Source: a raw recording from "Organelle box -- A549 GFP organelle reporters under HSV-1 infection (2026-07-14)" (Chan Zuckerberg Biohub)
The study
Live A549 human lung adenocarcinoma cells, each well carrying one GFP-tagged organelle marker, were left uninfected or infected with mCherry-tagged herpes simplex virus 1 (MOI 3) and imaged on a spinning-disk confocal every 3 h.

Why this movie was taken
It is one of 18 uninfected control fields for this marker, for comparison with 32 infected fields; nobody chose it for what it shows. Top left: GFP-tagged MAP1LC3B, a marker for autophagosomes (maximum projection, which may not span the cells' whole depth). Top right: label-free phase, one plane. Bottom left: the virus's mCherry channel, one plane; no virus was added to this well. Bottom right: Hoechst (DNA), one plane. Scale 0.351 µm per pixel. Seven frames, at 0, 3, 6, 9, 12, 15 and 18 h after virus was added to the infected wells. Cells can move, divide or detach unseen between frames. Fluorescence is reduced in size and shown with gamma 0.7 and fixed contrast; the brightest parts can saturate. Bleaching, drift and focus are not corrected.

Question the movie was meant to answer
Without infection, do the amount and distribution of the MAP1LC3B signal, the cells and their nuclei change over 18 h, and if so how?

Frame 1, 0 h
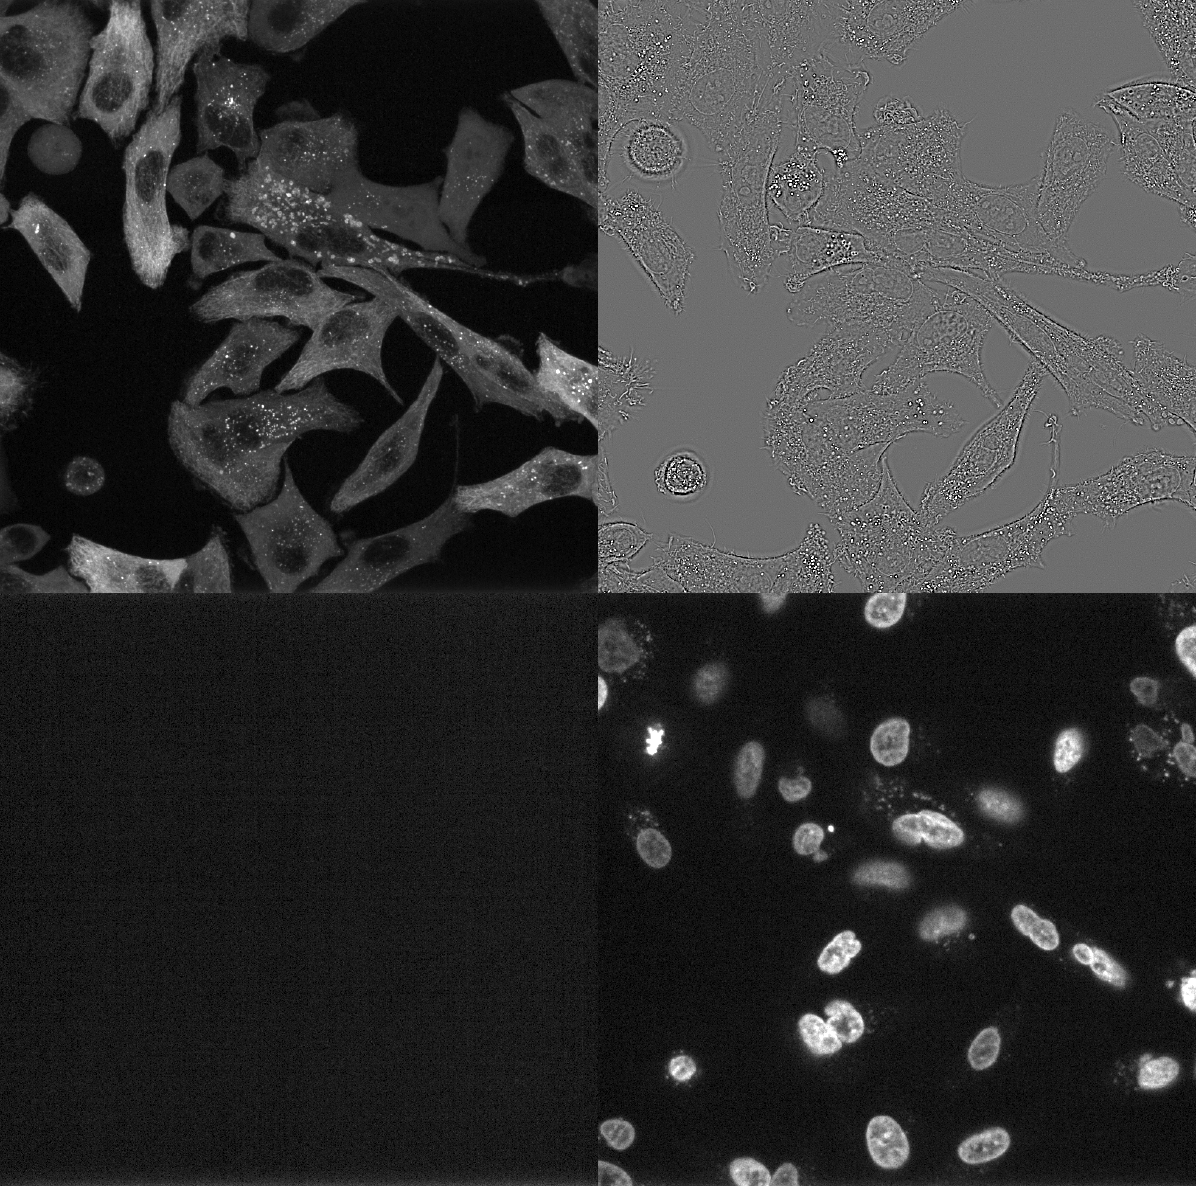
These A549 cells carry GFP-tagged MAP1LC3B, which normally moves between a soluble cytosolic pool and a lipid-bound form. When autophagy begins, LC3 is conjugated to phosphatidylethanolamine on the growing autophagosome membrane, so diffuse signal becomes puncta; fusion with lysosomes then degrades the cargo and the LC3 inside. A snapshot of puncta therefore reports the balance of formation and clearance, not flux. This uninfected field sets the baseline against which effects of HSV-1 can be judged, and its virus channel is blank, as expected.

At 0 h basal autophagy is very uneven. Most spread cells hold mainly diffuse or finely fibrous cytoplasmic LC3, dimmer over the nucleus, with a few small puncta, whereas one elongated cell in the central cluster is packed with large ones, and another below has a dense perinuclear group. The first also has Hoechst-positive cytoplasmic specks, possibly dye in lysosomes or mitochondrial DNA, so its degradative compartment may be enlarged or stalled.

The population is subconfluent, covering about half of the field, and cycling: one rounded cell has compact, irregular chromatin consistent with a metaphase plate, and its LC3 is nearly all diffuse. A second, smaller round cell is not in mitosis: its round nucleus has a smooth outline and excludes LC3, and puncta lie around it, so it is probably a loosely attached interphase cell or an early dying one. Several cells have lobed or paired nuclei, and some have small satellite DNA bodies, suggesting earlier faulty divisions.

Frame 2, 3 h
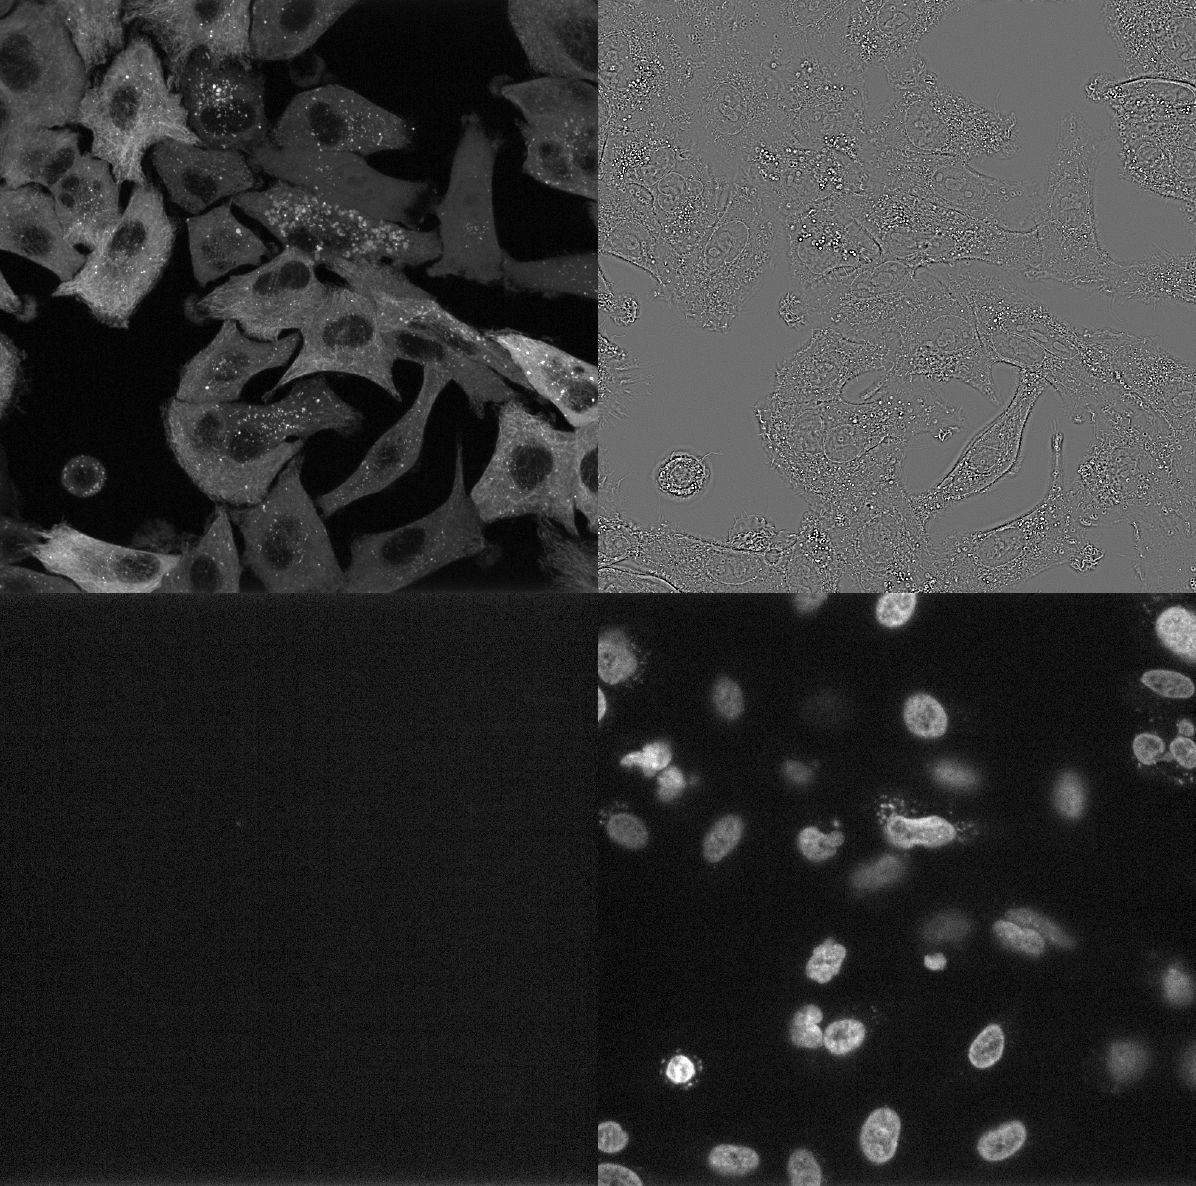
Over these 3 h the culture carries on with division and migration, while basal autophagy stays as uneven as before. The rounded metaphase cell is gone, and two adjacent flattened cells now occupy its place. They are almost certainly its daughters, although the division itself fell between frames. Their bright, lobed nuclei hint at imperfect chromosome segregation or incomplete nuclear re-formation. Both show small LC3 puncta, four to six times as dense as in the mostly diffuse mitotic cell; LC3 puncta are known to be fewer in mitosis in other cell lines (PMC5129964).

The smaller round cell has stayed rounded, with compact DNA ringed by clearer Hoechst specks. Its nucleus keeps an interphase outline about 11 µm across and its LC3 still forms puncta, so it is a living cell that has not spread, not one held in mitosis; slow dying remains possible.

The heavily punctate cell keeps its large LC3 bodies and perinuclear Hoechst specks while appearing to retract its long tail, but the brightest bodies are about half as many, so clearance probably exceeds formation. The perinuclear group in the cell below has as many puncta but fewer bright ones, perhaps also through clearance. Neighbours have changed shape and shifted position. The virus channel stays blank except for one dot, which coincides with a compact Hoechst and GFP body beside a lobed nucleus; in an uninfected well this is probably autofluorescence, so that body is not a secure micronucleus.

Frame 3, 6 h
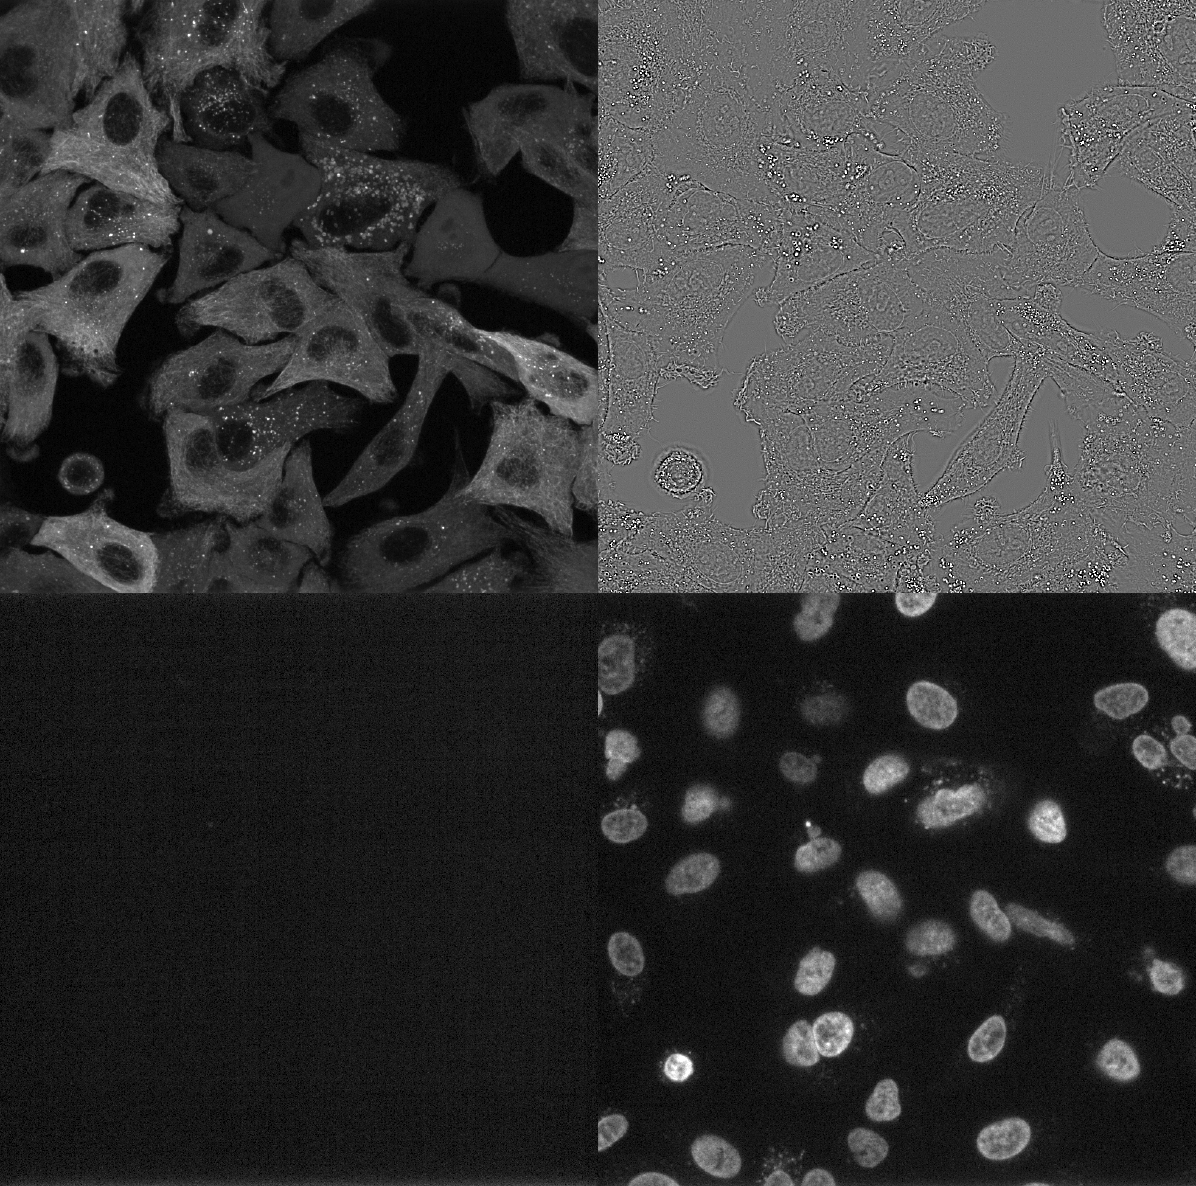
The cells keep spreading and cycling, with no field-wide shift of LC3 into puncta. The two presumed daughters have moved apart and their nuclei are rounder and less bright, as expected if chromatin decondensed in early G1. One still carries a small bud, so a segregation error may have persisted. Near the lower edge, one large nucleus has been replaced by two smaller ones in adjacent cells, probably through another unseen division.

The heavily punctate cell has shortened and broadened, and its LC3 bodies now lie around the nucleus while the Hoechst specks persist. The redistribution could simply follow its change in shape. Its total punctate LC3 is much as at 3 h, so formation and clearance may be roughly balanced over this interval, or clearance slow. The cell below also keeps a dense group around its nucleus, which weakens my suggestion of clearance at 3 h.

The small round cell remains unspread after 6 h, with a compact but smooth-outlined nucleus and LC3 puncta around it. That fits an interphase cell that has not attached well; nothing yet shows it dying. Sharper nuclei elsewhere mostly reflect the single focal plane, not DNA gain.

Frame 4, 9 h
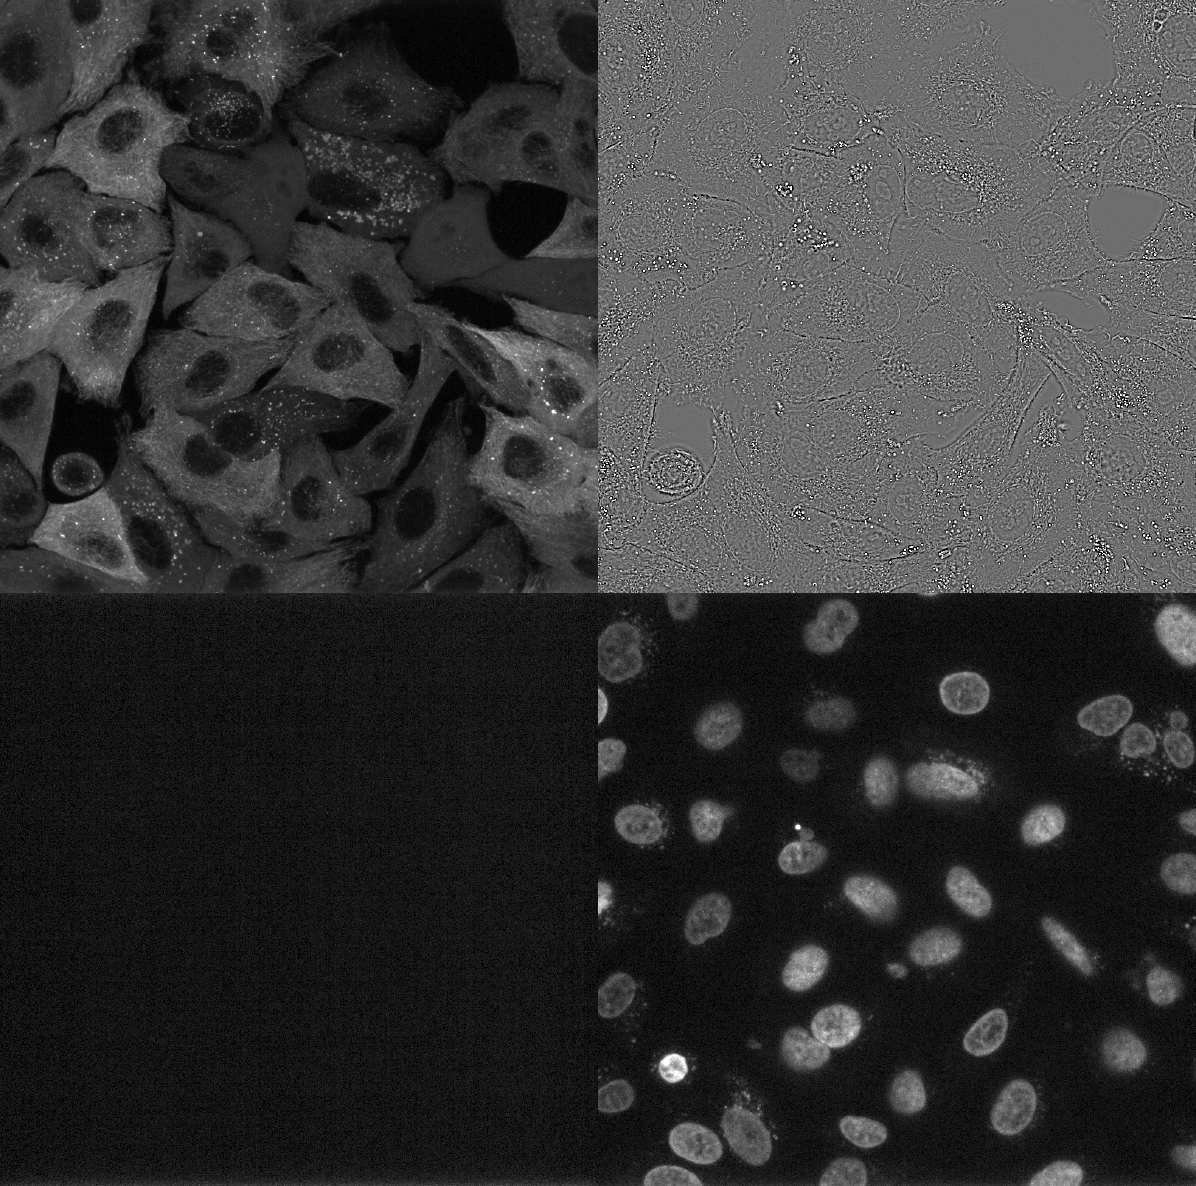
The culture keeps growing into its free space without a field-wide autophagic response. Cells have flattened and migrated into several gaps, including much of the space in the lower part of the field, and no new mitotic figure is visible.

LC3 remains a property of individual cells. The heavily punctate cell still carries many bodies after 9 h, now across a broad polygonal body, though they are much dimmer than at the start; its Hoechst specks gather on one side of the nucleus. The cell below has a looser group of puncta, partly strung along its extension. The group holds about a quarter fewer puncta than at 6 h and few of the brightest remain, so clearance probably adds to dispersal. A bright cell at the right edge appears to have gained larger perinuclear puncta, probably a local shift in formation or turnover. A cell that has moved in from the lower edge also combines puncta with Hoechst specks, in keeping with dye collecting in lysosomes.

The small rounded cell is intact, with LC3 puncta around a bright nucleus about 11 µm across, so it is neither lysing nor in mitosis; it has simply not spread. Satellite DNA bodies persist, one farther from its nucleus, as expected of micronuclei.

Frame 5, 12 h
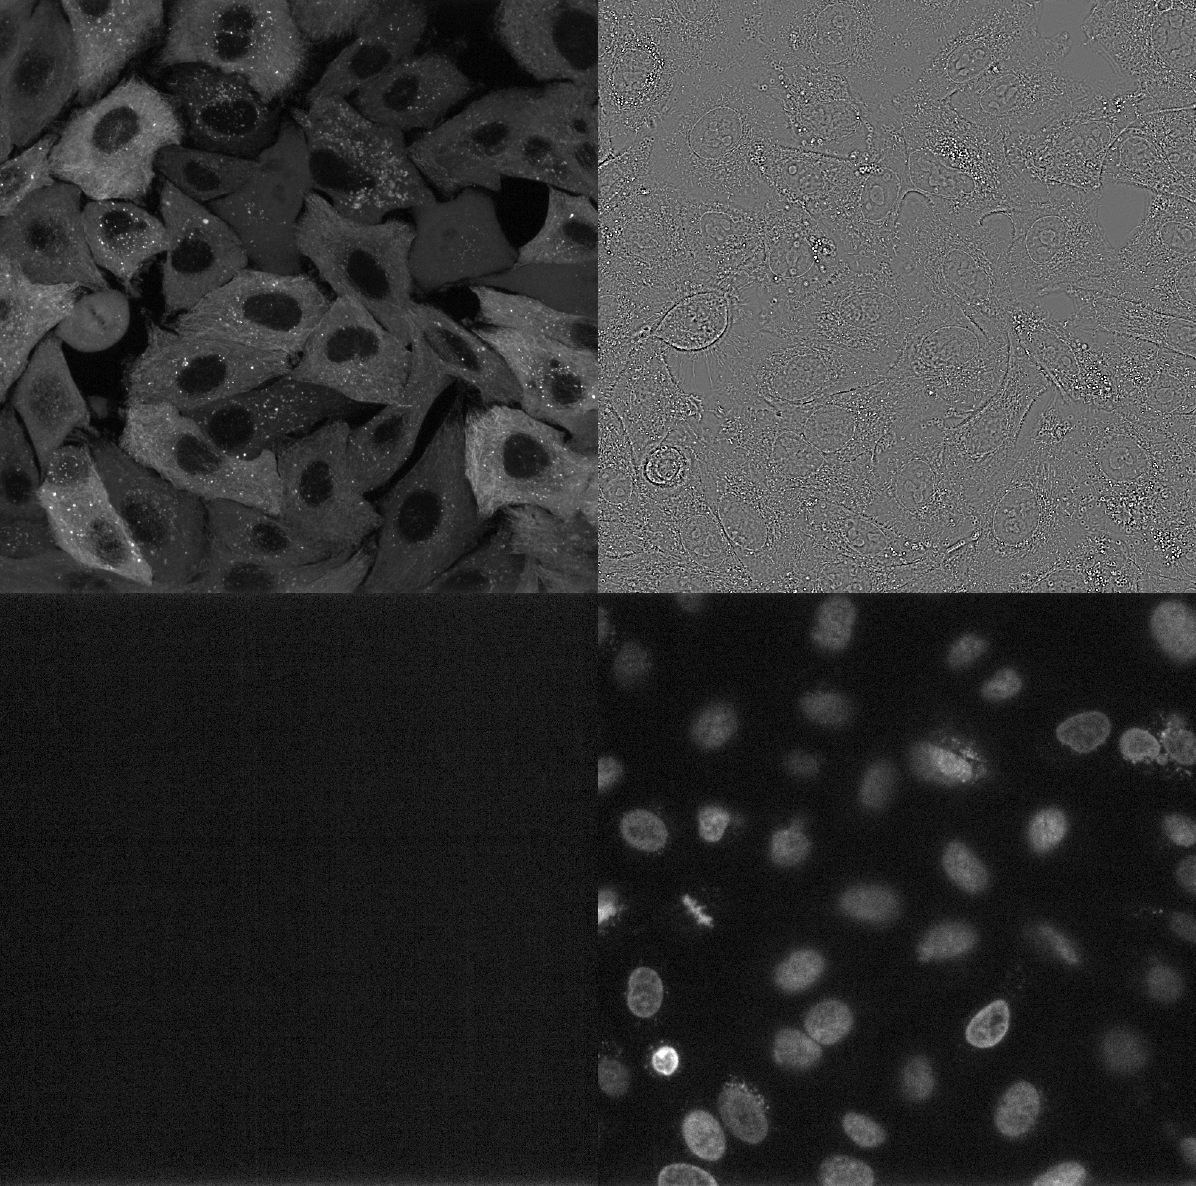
The culture remains proliferative, and this interval catches one cell entering mitosis. A spread cell at the left with an interphase nucleus at 9 h has rounded up, aligned its chromosomes in a metaphase plate and left fine retraction fibres on the substrate. Its LC3 is now almost wholly diffuse, matching the 0 h mitotic cell and probably reflecting reduced autophagosome formation, although clearance could contribute. Near the top, two adjacent cells with smaller nuclei replace one large cell, so an unseen division is likely; both carry LC3 puncta and occupy much of the former gap.

The heavily punctate cell has lost many of its brightest LC3 bodies, its punctate signal falling by about 40% while its diffuse LC3 holds steady, but its Hoechst specks persist. Partial clearance would explain this and argues against a completely stalled compartment, though a focus change may contribute. Meanwhile, the bright cell at the lower left gains larger puncta as it extends to the small round cell, which is still refractile and unspread. Their overlap does not establish engulfment. Autophagy still varies cell by cell.

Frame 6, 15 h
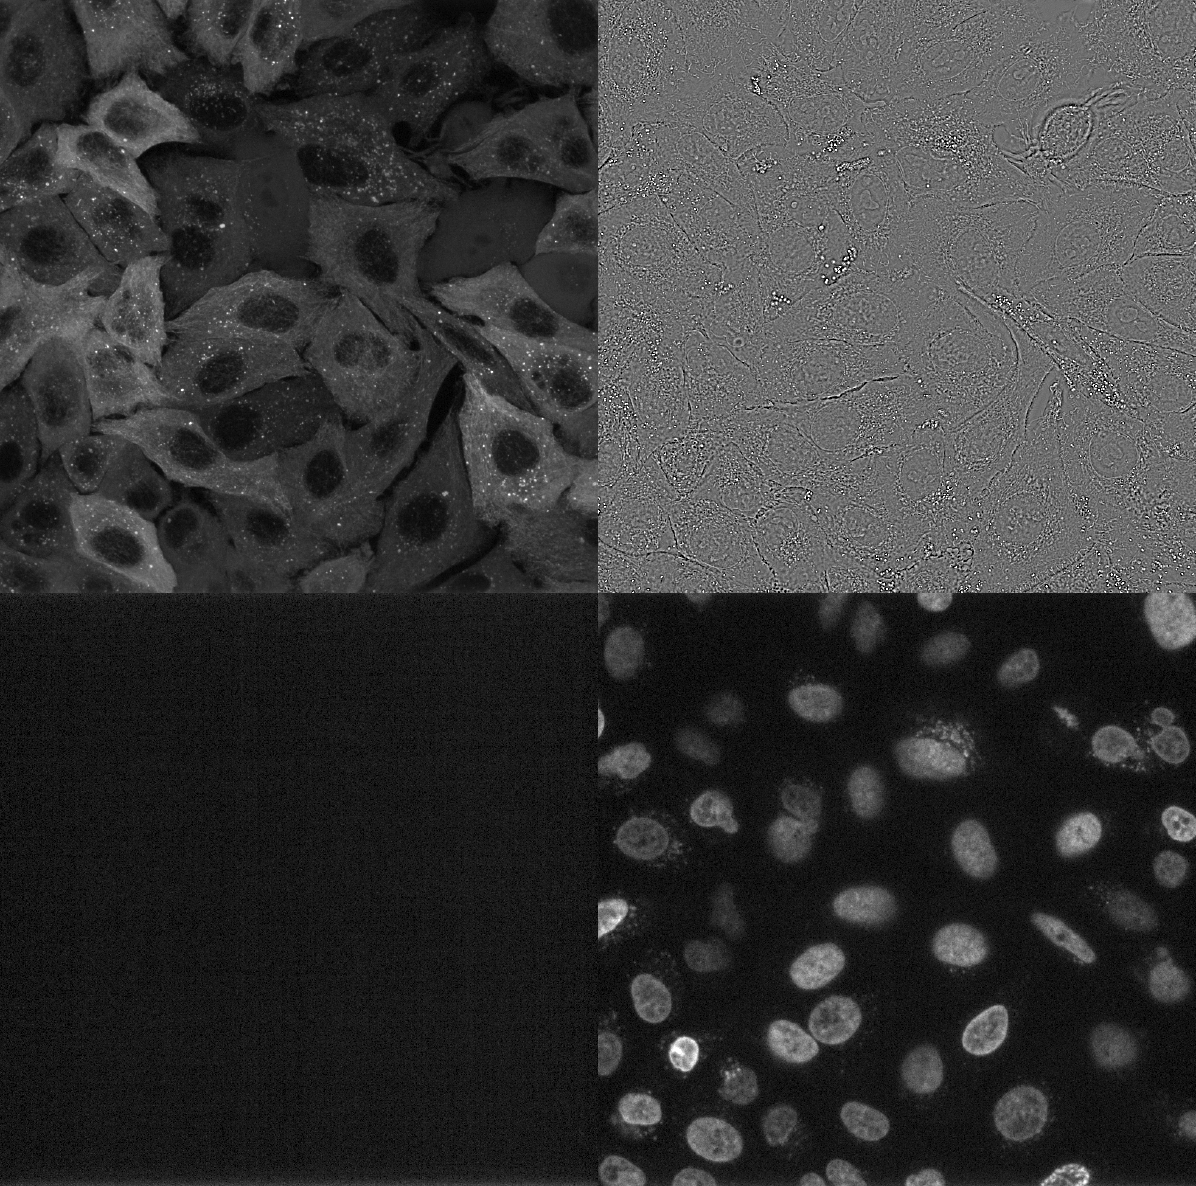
The culture has become nearly confluent, covering about 80% of the field, because cells keep dividing and spreading. The metaphase cell at the left has been replaced by two adjacent spread cells, almost certainly its daughters. Both carry LC3 puncta, so autophagosomes reappear within 3 h of its mostly diffuse mitotic state. Paired smaller nuclei replace single ones in the bright upper-left cell and probably in a cell near the lower left, suggesting more unseen divisions; a top-edge cell with a bilobed nucleus is now two cells. At the upper right, an interphase cell has rounded into metaphase, with retraction fibres and dim, largely diffuse LC3, and a nucleus cut by the lower edge shows the threadlike chromatin of prophase.

Two neighbours left of the heavily punctate cell, clearly separated at 12 h, now share an apparently continuous cytoplasm with two touching nuclei. They may have fused, but one sliding over the other would look similar in projection.

The long-rounded cell appears to have flattened into an angular shape, with a clear nuclear outline and small LC3 puncta. It was probably late to spread.

The bright lower-left cell has lost most of its large puncta, probably by clearance, while the heavily punctate cell keeps many dim ones. Its Hoechst specks, like others, look clearer partly through focus. Basal autophagy still varies cell by cell.

